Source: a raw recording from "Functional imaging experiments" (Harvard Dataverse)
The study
27 tethered adult flies, each with one mushroom body output neuron type labelled (MBON03, MBON04 or MBON22), were imaged in five 5-minute trials: alone, before a second fly was let in, during its entry, and 1 h and 2 h later. Flies were single- or group-housed (inferred from file labels); some never met a second fly.

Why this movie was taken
It is epoch 2 of 5 for one single-housed (inferred) female Drosophila, head-fixed on an air-supported ball, with the second fly in a waiting room, out of sight. Her alone trial is the control. Neurites of MBON04 express GCaMP6s and tdTomato. Three panels show one two-photon plane: top, GCaMP6s (green, calcium); middle, dF/F (black, 0 or less, to pale yellow, 3.5 or more; F0 is each pixel's 20th percentile, with dim pixels damped); bottom, tdTomato (magenta, calcium-insensitive structure). 300 frames, 1.00 s apart, each the mean of 8 raw frames; 0.311 µm/pixel; orientation unknown. No timed stimulus; walking is not shown. Rigidly aligned and smoothed; focal drift, deformation and bleaching are uncorrected, so changes shared with tdTomato may not be calcium. The authors excluded the first minute, as laser onset appeared to affect fluorescence.

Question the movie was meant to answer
What is MBON04 calcium activity like, in time and across its neurites, while the second fly is nearby but out of sight?

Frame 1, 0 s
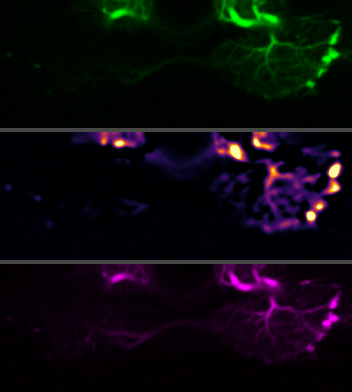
MBON04 is a mushroom body output neuron. In other work it is glutamatergic, with sparse dendrites in the β′2 compartment and dense axons in both hemispheres [PMC4273437]. Kenyon cells excite it through acetylcholine, dopaminergic neurons tune those synapses, and other output neurons also contact its axon directly [PMC7909955]. Activation of a group of output neurons that includes it can drive avoidance [PMC4273436]. Spikes and synaptic input raise calcium in its neurites, so GCaMP6s reports activity with a decay of about a second or more, while tdTomato shows the structure. The experiment asks whether a hidden fly, perhaps sensed by smell or sound, changes this ongoing activity; that needs comparison with her alone trial.

The plane cuts thick, bright neurites in both hemispheres and a fan-like arbor on one side, with fine branches, swollen varicosities along its outer edge and faint processes crossing the midline. Which parts are dendrite or axon cannot be assigned from this plane alone.

The neuron appears to start in a high-calcium state: dF/F nears or exceeds 3.5 in the varicosities and parts of the thick neurites, is moderate in the main branch, and is low in fine twigs and the opposite side's faint processes. However, laser onset may contribute, and one frame cannot show whether tdTomato is also raised, so this is not evidence of a social response.

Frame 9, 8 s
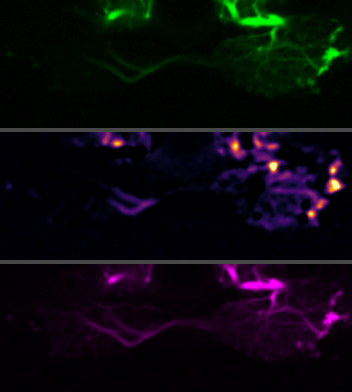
MBON04 brightens within the first second and then fades, before the brain shifts through the imaging plane. From 0 to 1 s, GCaMP6s rises by about 15 to 20% in the fan's fine branches; by 5 s it has lost roughly 11 to 15% of that peak, while tdTomato there changes by only a few per cent. The opposite arbor brightens too. So the fall is not depth alone. Calcium may truly jump and decay, but her alone trial starts the same way, which favours an effect of scanning onset, such as a response to the laser light or a change in the indicator's fluorescence.

Between about 5 and 8 s, both markers change together. The thick neurite of the fan-bearing hemisphere straightens into a bar, the fan's main branch gives way to other branches, and the midline-crossing process brightens and shows a clear fork on the opposite side. Neurites do not remodel like this in seconds, so tissue movement is the likely cause, perhaps from the fly's own muscles, although her behaviour is not shown. The fork's higher dF/F and the dimmer varicosities therefore cannot be read as calcium moving between compartments.

This also weakens my earlier "high-calcium state": dF/F can be high simply because bright neurites occupy pixels that are dark at other depths.

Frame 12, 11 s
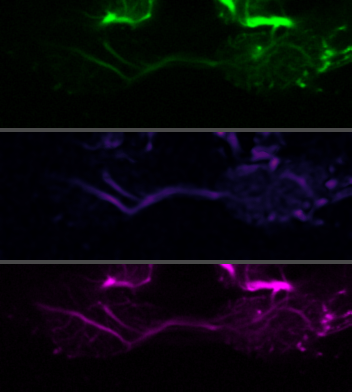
The imaging plane continues to move through MBON04, now revealing that the neuron arborizes in both hemispheres. The midline-crossing process strengthens in both markers and, by 11 s, joins a rounded field of fine twigs opposite the fan, clear in tdTomato but faint in GCaMP6s. This corrects my description of a one-sided arbor. Paired fields joined across the midline would suit the dense bilateral axons described for this neuron [PMC4273437]; they could also include the β′2 dendrites of the left and right cells, and I cannot tell which here.

dF/F falls across the fan, its outer varicosities and the tops of the thick neurites, slowly at first and then sharply from 10 to 11 s. In the same seconds, tdTomato shows the large varicosity giving way to smaller ones and the main branch fading, so much of this fall is probably depth change. GCaMP6s drops somewhat more than tdTomato in the fan's fine mesh, leaving room for a real decline that continues the fade after scanning began. Nothing here indicates a response to the hidden fly.

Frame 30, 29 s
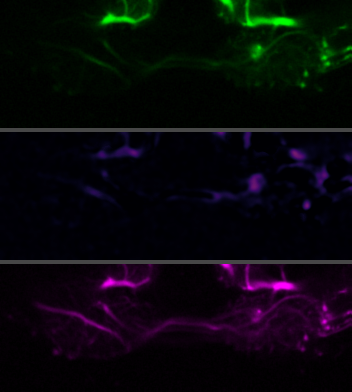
MBON04's calcium probably settles gradually here, on top of continued tissue movement. From 11 to 26 s, dF/F fades slowly in the midline-crossing process, its fork and the fan's fine mesh. The same neurites stay largely in view in tdTomato and dim less, most clearly in the long branch opposite the fan. This strengthens the case for a GCaMP6s-specific decline, perhaps from falling tonic input or firing. Decay of a laser-onset effect or faster GCaMP6s bleaching could look the same, and this is still within the minute the authors excluded.

Between 26 and 29 s the plane shifts again: tdTomato also shows the fork's junction fading, the crossing process separating into two strands and an arched branch emerging in the fan. The rounded swelling at the fan's midline side enlarges in both markers, more strongly in GCaMP6s. A local calcium rise there is possible, but its dF/F also rose weakly near 20 s and faded, so depth wobble is the safer reading.

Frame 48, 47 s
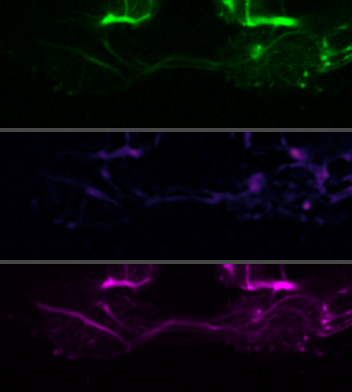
MBON04 shows a weak, diffuse calcium rise at the very end of this interval. Between 46 and 47 s, GCaMP6s increases in the fan's fine mesh, the two midline-crossing strands and some twigs and tips opposite, by roughly 5 to 15% relative to tdTomato. Shared synaptic drive or firing could raise calcium across both arbors like this, but it rests on one time point, and a small depth shift remains possible. Bleaching alone cannot explain a rise.

Before that, the neuron's calcium stays low and nearly flat. dF/F in the midline-side swelling, parts of the thick neurites and an outer varicosity goes up and down together, higher near 32, 38 and 44 s and lower between, but tdTomato in the swelling rises and falls almost exactly in step. Tissue wobble is therefore the cause, exaggerated by dF/F where the 29 s shift left a low F0.

The arbor otherwise holds its new position, and the swelling's persistence favours that shift over a brief local transient. All this falls within the excluded minute.

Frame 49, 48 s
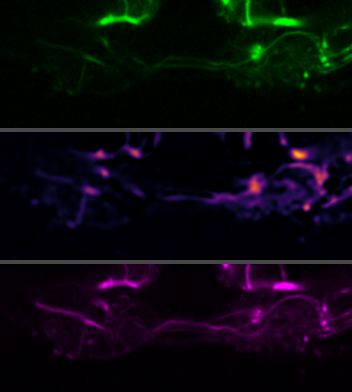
MBON04's calcium probably rises further in both arbors, and the brain shifts in the same second, so only part of the jump can be read as activity. dF/F climbs in the midline-side swelling, the arched branch, the outer varicosities and the fine mesh between them. In tdTomato, the swelling also brightens strongly and changes shape, so its very high dF/F is mostly movement. In the opposite arbor, the long branch loses its midline end while a side twig appears in both markers, as expected if the plane moved to another depth.

The best evidence for calcium is that GCaMP6s outpaces tdTomato on both sides at once: in the fan's mesh it gains about 29% against 13%, and in the opposite arbor's twigs about a third against 5%. Synaptic drive or spiking reaching both arbors could produce this, extending the weak rise at 47 s. The opposite twigs look faint in dF/F mainly because their GCaMP6s signal is dim. Nothing links this to the hidden fly, and it falls within the excluded minute.

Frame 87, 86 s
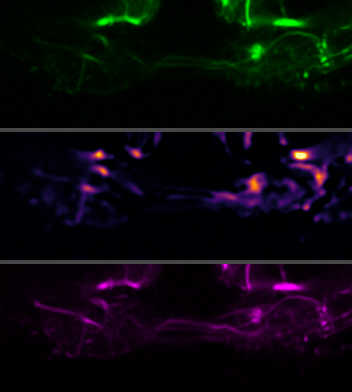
MBON04's calcium probably fluctuates across the whole visible arbor here, rather than holding the rise seen at 48 s. GCaMP6s fades to a low near 58 to 64 s, jumps at 65 to 66 s, stays high until about 71 s, falls back by 77 s and climbs again to a high at 84 to 86 s. The fan mesh and the fine twigs opposite change together. The opposite twigs give the cleanest evidence: their GCaMP6s rises by about half from 61 to 70 s and falls back by 77 s, while their tdTomato stays within a few per cent. Shared synaptic drive or spiking that spreads through the neurites could produce this, and it strengthens the case for activity shared by both arbors.

Depth changes still contribute. The midline-side swelling brightens and dims in tdTomato almost in step with GCaMP6s, and tdTomato in the fan's mesh rises somewhat with each calcium rise. A curved twig opposite the fan becomes clearer in both markers, and the fan's outermost long branches lose dF/F early as their tdTomato later weakens. The very high dF/F of the swelling and thick neurite should therefore not be read as strongest activity. The later fluctuations fall after the excluded minute, but nothing timed links them to the hidden fly.

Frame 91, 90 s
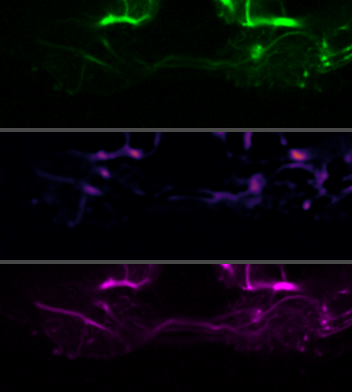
MBON04's calcium probably ebbs across both arbors from 86 to 89 s, before the brain shifts depth again. GCaMP6s falls by about 10 to 15% relative to tdTomato in the fan's inner mesh and the twigs opposite. Reduced synaptic drive or firing, smoothed by GCaMP6s decay, could produce this shared decline, so the high at 86 s looks like another fluctuation rather than a lasting rise. The midline-side swelling dims equally in both markers over these seconds, so its falling dF/F is movement.

The much steeper dF/F drop from 89 to 90 s is mostly movement. In tdTomato, the swelling shrinks, the arch's outer end fades and the opposite long branch regains its midline end, suggesting a partial return toward the depth lost at 48 s. A dF/F bridge appearing along the opposite thick neurite, as its outline changes in both markers, fits the same shift. In the fan's mesh, both markers drop by nearly the same fraction in that second; the opposite twigs may still be losing a little calcium. These fluctuations cannot be tied to the hidden fly.

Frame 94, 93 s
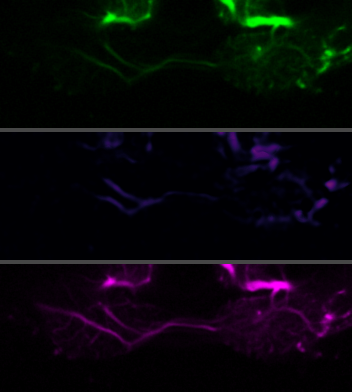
MBON04 shows no clear calcium event here; the brain mostly moves again, returning close to the depth seen before 29 s. From 90 to 91 s both markers hold nearly steady, so the steep fall at 90 s does not continue. At 92 s dF/F fades in the midline-side swelling, arched branch and thick neurites. A small real calcium decline could contribute, but tdTomato already shows the opposite long branch lengthening toward the midline.

By 93 s the fork is back opposite the fan, the crossing strands merge into one main process, the swelling shrinks and the thick neurite fills out into a bar, in both markers. Reappearance of the same fork confirms that movement, not remodelling, hid it. This depth also shows a short stalk apparently linking the bar to the fan's arched branch, so thick neurite and arbor are probably continuous.

The moderate dF/F in the fork and the fan's outer edge mainly reflects these neurites re-entering the plane, not new activity or a social response.

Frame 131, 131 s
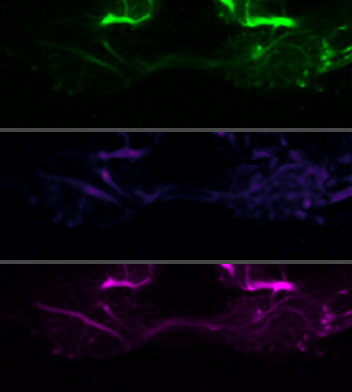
MBON04 probably goes through three arbor-wide calcium rises here, the second the longest. GCaMP6s is low at 100 s, jumps at 103 to 104 s and fades by about 110 s. It jumps again at 112 to 113 s, peaks near 117 s in the fan's mesh and arched branch, with smaller gains in the crossing process and faint opposite twigs, and declines to a low by 127 to 129 s. Over this time tdTomato keeps the same fork, stalk and arch without matching brightening. Shared synaptic drive or sustained spiking would raise calcium in both arbors like this, supporting the fluctuations proposed at 86 s.

Movement is not absent: tdTomato shifts abruptly just as the rises begin at 103 and 113 s, and at the fan's outer edge one varicosity weakens while a neighbouring neurite strengthens, then this reverses at 125 s. A small depth wobble could add to the signal, or the fly may move as the neuron becomes active.

By 129 to 131 s a third rise begins and the plane clearly shifts again. In both markers the fork's junction fades, the crossing process broadens and an oblique branch replaces much of the arch. Yet GCaMP6s gains about a fifth relative to tdTomato in the fan's mesh, and a similar amount opposite, so much of the mesh's renewed dF/F is probably calcium. No timed cue links these rises to the hidden fly.

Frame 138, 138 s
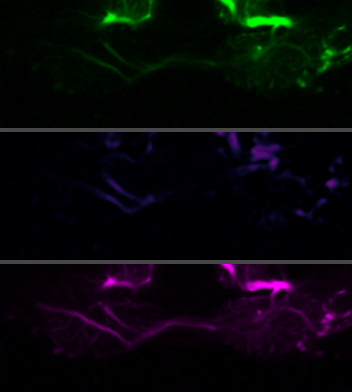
MBON04's calcium probably declines across both arbors over these seconds. From 132 to 137 s, dF/F drains from the fan's fine mesh and weakens in the opposite long branch and crossing process, while tdTomato keeps much the same mesh, branch and crossing process. Falling synaptic drive or firing, smoothed by GCaMP6s decay, could produce this shared, several-second fade. Bleaching seems too slow to explain it, given the earlier recoveries. The decline supports reading the mesh's dF/F at 131 s as real calcium, a shorter rise than the one that peaked near 117 s.

Depth changes frame this decline. A small shift from 131 to 132 s redistributes dF/F toward the arched branch. By 138 s the stalk and arch are clear again in tdTomato and the oblique branch has faded, so the mesh's final loss is partly movement. The dF/F left in the stalk, thick neurite edge and a few outer varicosities probably reflects that shift rather than local activity. No timed cue ties this to the hidden fly.

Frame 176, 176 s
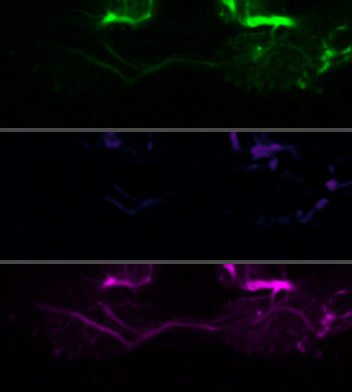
MBON04 settles into a low-calcium period, the longest quiet stretch so far. The decline seen at 138 s carries on mainly until about 165 s: GCaMP6s keeps weakening in the fork, and until about 153 s in the twigs opposite, then stays low. The fan's mesh remains near its own baseline throughout. tdTomato keeps the same fork, stalk, arch and twigs, so the fork's loss of GCaMP6s signal, roughly a fifth relative to tdTomato, is probably not a depth change. Weaker synaptic drive or less firing could explain it, although faster GCaMP6s bleaching may contribute to the slow residual dimming. Low dF/F means low relative to each pixel's baseline, not that the neuron is silent.

Brief lifts of dF/F near 152 and 162 s come with brightening of the same neurites in tdTomato, so they are mostly tissue wobble. The thick neurites, stalk and outer varicosities hold moderate dF/F that follows these small shifts, which supports the view that their signal mostly reflects depth rather than local activity. The hidden fly evokes no obvious sustained rise here, though her alone trial is still needed for comparison.

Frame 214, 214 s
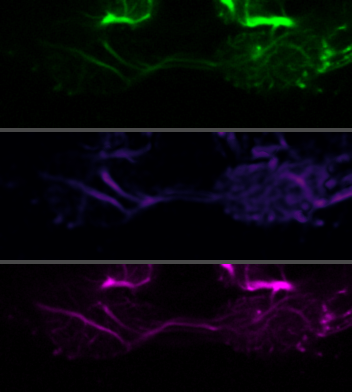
MBON04 leaves its quiet period abruptly and probably undergoes two arbor-wide calcium rises, the second stronger. After a low from 182 to 188 s, GCaMP6s jumps within about two seconds, by 190 s, in the fan's mesh, arched branch, crossing process and opposite branches: it gains about a third relative to tdTomato in the fan, and a similar amount opposite. It stays high until about 197 s and falls by 199 to 201 s. The mesh then climbs in steps, at 207 to 210 s and again at 213 to 214 s, to its highest level of this interval. tdTomato in the mesh rises by only about a tenth, so renewed synaptic drive or spiking is likely. The fork's recovery also argues against bleaching as the main cause of its earlier dimming.

Depth wobble accompanies these rises, and the tissue shifts most sharply in the very seconds they begin, at 189 and 207 s. An outer varicosity dominates at 182 and 201 s, while a neighbouring neurite replaces it at 195 and 214 s. Yet within each similar-depth pair, the later frame has more dF/F, in the fork at 201 s and the mesh at 214 s, favouring real calcium. Calcium may increase when the fly moves: in other work, walking raises activity across most of the fly brain [PMC10168698], although her behaviour is not shown here. Nothing links this to the hidden fly.

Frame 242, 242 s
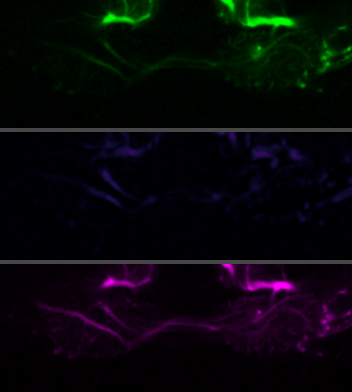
MBON04 probably keeps fluctuating across both arbors, then drops abruptly to a low-calcium state. The high at 214 s fades by about 220 s. dF/F then partly recovers by 227 s in the arched branch, stalk, fork and mesh, weakens at about 230 s and climbs again to a peak at 236 s in the fan's mesh, crossing process, fork and opposite twigs. By 242 s nearly all of it is gone from the mesh and arch, and little remains in the fork.

This last fall is among the best evidence for real calcium change. The fork, stalk, arch and fine twigs look almost the same in tdTomato at 214 and 242 s, while GCaMP6s dims in the mesh and opposite branches; relative to tdTomato, the fan loses about 30% of its signal between 236 and 242 s. A loss of synaptic drive or firing shared by both arbors could do this within GCaMP6s decay; bleaching would be too slow.

The 236 s peak again coincides with the outer neurite replacing its neighbouring varicosity, so depth wobble may inflate it, and the link between calcium and movement gains some support. Nothing timed ties these changes to the hidden fly.

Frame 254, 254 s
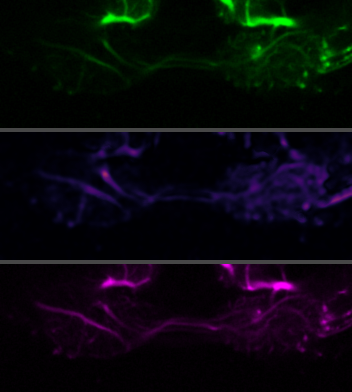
MBON04 leaves the low state seen at 242 s and probably produces two quick, arbor-wide calcium rises, the second stronger in the fan. dF/F sinks slightly further at 244 s and stays low to 246 s. By 248 s it has spread through the fan's mesh, arched branch, crossing process, fork and fine twigs opposite. It partly fades at 250 to 252 s, then climbs again by 254 s, most strongly in the mesh. tdTomato in the mesh stays level or dims slightly, so bursts of synaptic drive or spiking shared by both arbors are likely, with GCaMP6s decay possibly bridging them.

Depth wobble contributes again: the outer neurite brightens at 248 and 254 s, and the fork's junction is weaker in tdTomato at 254 s. Yet at apparently similar depths, the mesh has more dF/F at 250 than 242 s, and at 254 than 248 s, which favours real calcium. The repeated pairing strengthens the suspected link with movement. Nothing timed ties it to the hidden fly.

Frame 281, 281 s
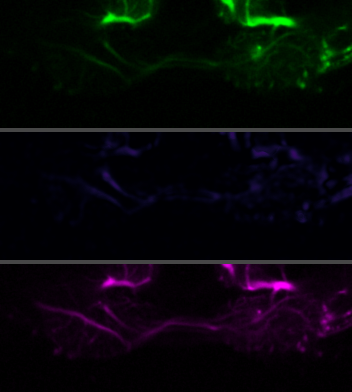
MBON04 probably goes through one more arbor-wide calcium rise, then returns to a low-calcium state. dF/F ebbs from 254 to 263 s and recovers by 267 s in the fan's mesh, crossing process and opposite branches. By 272 s the mesh is already falling while the swelling, arched branch and one outer varicosity stay high or brighten. This is probably a small depth shift on top of declining calcium rather than local activity. By 281 s little dF/F remains, although tdTomato still shows both arbors.

Frames at similar depth support a real decline: judged by the outer neurite, the mesh has less dF/F at 277 than 259 s, and at 281 than 263 s. Weaker synaptic drive or firing shared by both arbors could explain this, with a small contribution from bleaching. The outer neurite remains bright at 272 to 277 s as the mesh fades, so calcium and movement are not tightly locked, and I now hold that link less firmly. Nothing timed implicates the hidden fly.

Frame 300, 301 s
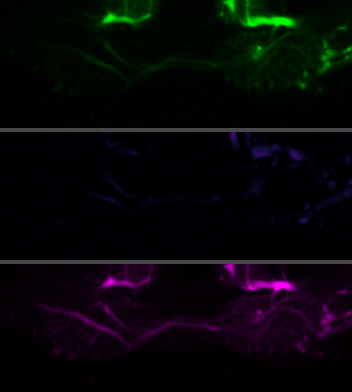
MBON04 ends the trial drifting down to a low-calcium state, with no further arbor-wide rise like those before 281 s. A slight lift near 283 s in the fan's arched branch and crossing process is not sustained. GCaMP6s then declines gradually over the last 15 s or so in both arbors; by 298 to 301 s, dF/F is almost absent from the fan's mesh and weak in the fork and crossing process, while tdTomato still shows the same structures. Reduced synaptic drive or firing probably continues the earlier decline. Some GCaMP6s bleaching may contribute, although the fan's signal relative to tdTomato ends no lower than in the quiet periods near 100 and 180 s.

At 288 and 295 s, the midline-side swelling, one outer varicosity and one end of the thick neurite brighten together in dF/F without a matching rise in the mesh. The outer neurite is more prominent at 292 and 301 s. This alternation suits small depth wobble better than local calcium events.

Across the trial, MBON04 probably fluctuates over seconds to tens of seconds, largely shared by both arbors, without an obvious sustained rise. Whether the hidden fly alters this pattern requires the alone trial.

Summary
MBON04 collects input from Kenyon cells, tuned by dopaminergic neurons. GCaMP6s reports the calcium that synaptic drive and spiking raise in its neurites; tdTomato shows their structure. Here its neurites form arbors in both hemispheres, linked by processes crossing the midline. This suits the dense bilateral axons described for the neuron, although dendrites may be included [PMC4273437].

In the first minute, which the authors excluded, GCaMP6s jumps within a second and fades over 20 to 30 s, probably an effect of scanning onset because her alone trial starts the same way. Brain movement also changes both markers at 5 to 11, 24 to 33 and 48 s, and again near 90 to 93 and 129 to 131 s. Calcium probably rises in both arbors at 48, 66 to 71 and 79 to 86 s, then at 104, 113 to 119 and 131 s. After a quiet period to 188 s, rises follow abruptly at 190, 207 to 214, 227, 236, 247, 255 and 267 to 270 s, separated by partial falls and a low at 242 to 246 s. From 281 s calcium drifts down to the end, while tdTomato structure persists.

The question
The movie answers this partly. While the second fly is hidden, MBON04 calcium probably fluctuates irregularly over seconds to tens of seconds, with quiet stretches and no obvious sustained rise. The changes are largely shared by both arbors and clearest in fine neurites. The best evidence is the contrast between 214 s and 242 or 301 s: GCaMP6s falls by about a third relative to tdTomato in the fan, while tdTomato shows nearly the same neurites. Thick neurites and varicosities are less reliable because depth shifts change their dF/F.

Her alone trial looks much the same: an early fade, a quiet stretch from about 20 to 93 s, then irregular rises shared by both arbors. After the first minute, the signal relative to tdTomato varies by about 12% in both trials. So this fly gives no sign that a hidden neighbour changes the pattern, but one fly cannot exclude an effect.

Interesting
First, the two arbors rise and fall together, with no lag visible at one frame per second, even after allowing for depth. If both arbors hold axons of the left and right cells, each would mix their signals and synchrony would be expected; shared input is the alternative. I am fairly sure of the synchrony, not its cause. Single-cell labelling with volumetric imaging, then cutting the crossing process, could test this.

Second, several rises begin in the same second as a brain shift, most sharply at 48, 104, 113, 131, 190 and 207 s, and the alone trial shows the same tendency. Falls are not marked in this way. Pairs of frames at matched depth still differ by up to about 45% in calcium signal, so movement does not explain it all. The fly may be starting to walk, which raises activity across most of the fly brain in other work [PMC10168698], but her behaviour is not shown. I am fairly sure of the coincidence and unsure of the cause. Ball tracking and a calcium-insensitive GFP control could separate these.

Third, the arbor opposite the fan has less than half the fan's GCaMP6s for the same tdTomato brightness, in all five trials of this fly, although the thick neurites differ little between sides. Resting calcium may differ between left and right, but unequal expression or optics could explain it. I am sure of the contrast only; calcium-saturated ratio calibration or lifetime imaging could test it.

